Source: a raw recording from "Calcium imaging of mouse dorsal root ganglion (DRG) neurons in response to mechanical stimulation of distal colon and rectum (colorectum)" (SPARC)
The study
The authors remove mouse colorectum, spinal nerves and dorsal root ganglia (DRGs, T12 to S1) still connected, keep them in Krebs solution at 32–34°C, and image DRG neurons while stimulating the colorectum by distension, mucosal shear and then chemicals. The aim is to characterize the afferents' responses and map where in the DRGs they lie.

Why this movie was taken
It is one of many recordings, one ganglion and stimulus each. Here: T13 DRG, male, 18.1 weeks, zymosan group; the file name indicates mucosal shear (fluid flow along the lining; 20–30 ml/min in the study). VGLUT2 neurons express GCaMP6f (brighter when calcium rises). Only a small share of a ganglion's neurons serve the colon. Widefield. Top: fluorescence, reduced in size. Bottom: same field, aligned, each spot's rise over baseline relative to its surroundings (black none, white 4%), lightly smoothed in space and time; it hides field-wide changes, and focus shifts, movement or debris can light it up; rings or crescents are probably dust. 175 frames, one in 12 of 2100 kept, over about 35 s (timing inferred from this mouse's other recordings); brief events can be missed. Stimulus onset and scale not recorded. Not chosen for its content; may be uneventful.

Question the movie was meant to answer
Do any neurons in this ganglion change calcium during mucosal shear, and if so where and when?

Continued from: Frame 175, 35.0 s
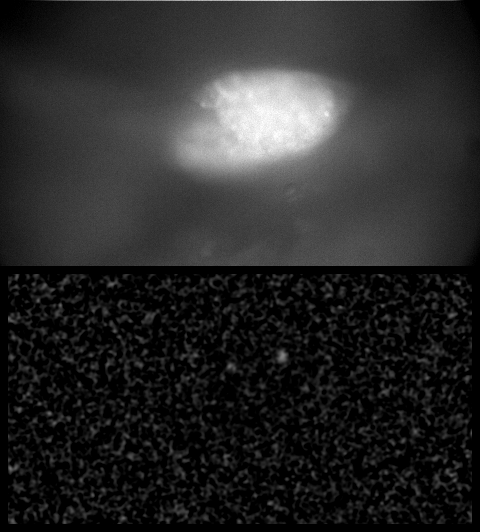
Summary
T13 DRG neurons carry spikes from peripheral endings toward the spinal cord. When a soma fires, calcium enters through voltage-gated channels, as known from other work, and GCaMP6f brightens. Here most VGLUT2 neurons stayed near baseline while probably four became active in staggered bouts. The first rose by about 0.6 s, sagged to about 0.8% at 3.0 s, peaked near 1.7% at 4.8 s and had largely recovered by 7 s. The second lifted from about 10 s, stepped up at 11.3 s and again at 12.9–13.3 s, stayed at the map's 4% ceiling until about 18.5 s (about 8% relative to its surroundings in the plain fluorescence), and cleared over the next three to four seconds. It fired more weakly from about 32.3 s. The third, near the dimmer lobe, lifted from about 26.6 s, peaked near 3% at 29.8 s, had mostly recovered by 32.8 s, and rose again to about 1.5% by 35.0 s. The fourth, about three cell widths from the first, climbed to about 2% by 35.0 s. Spike trains followed by extrusion and mitochondrial uptake probably shaped these signals.

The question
The movie answers this partly. Neurons did change calcium during the recording. The second neuron is the clearest case (13.3 s at the ceiling, 19.1 s falling), followed by the third (28.4–32.0 s), the first (0.6–6 s) and the fourth (33.6–35.0 s, cut off by the end). All lie in the main body, none convincingly in the dimmer lobe. Whether mucosal shear drove them is not answered: stimulus onset is unknown, onsets were staggered, and no cell was identified as colonic. Other recordings of this ganglion argue against a purely shear-driven reading. At the first neuron's position a soma is already bright from the start of a distension recording and of another shear recording, so ongoing discharge is a likely account for that cell. The third and fourth positions also brighten during that distension recording, though tissue movement makes the third less certain. Only the second position showed no clear rise in the three other recordings compared, two of them apparently at a different focal level, so it is the best remaining candidate for a shear response, though one recording cannot show it. In earlier work, mucosal afferents were recognized by responding to luminal shear but not distension (PMC6513768), a test that needs timed trials on this cell. The margin patches may reflect movement. Weak, deep or brief responses could be missed.

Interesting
1. The second active neuron loaded calcium in two steps, then held it for several seconds. This could mean intrinsic bursting or an afferent driven by continuing flow. I am confident of the stepped rise, unsure of its cause. Recording the axon's spikes during timed flow, then blocking conduction between gut and ganglion, would separate them; in a mouse model of inflammatory pain, lidocaine on the nerve silenced spontaneous firing seen in DRG somata (PMC11017743).

2. Active cells mostly took turns, but three overlapped near the end, and two probably fired again after earlier bouts. Different thresholds, fluctuating input or independent spontaneous discharge could explain this; four cells are too few to show a rule. Repeated flow and no-flow trials in zymosan and control mice would test it.

3. The small bright spot near the ganglion's end brightened smoothly by about a fifth over the first 8.4 s and then stayed nearly steady, unlike any firing neuron here; its brief rise in the change map near 8.9 s is probably the top of that ramp. At about half a soma's width, it may be a small superficial or non-neuronal body settling into focus, although the rest of the ganglion's texture did not sharpen with it. Focal stacks, a calcium-independent channel and post-recording neuronal and macrophage staining would identify it.

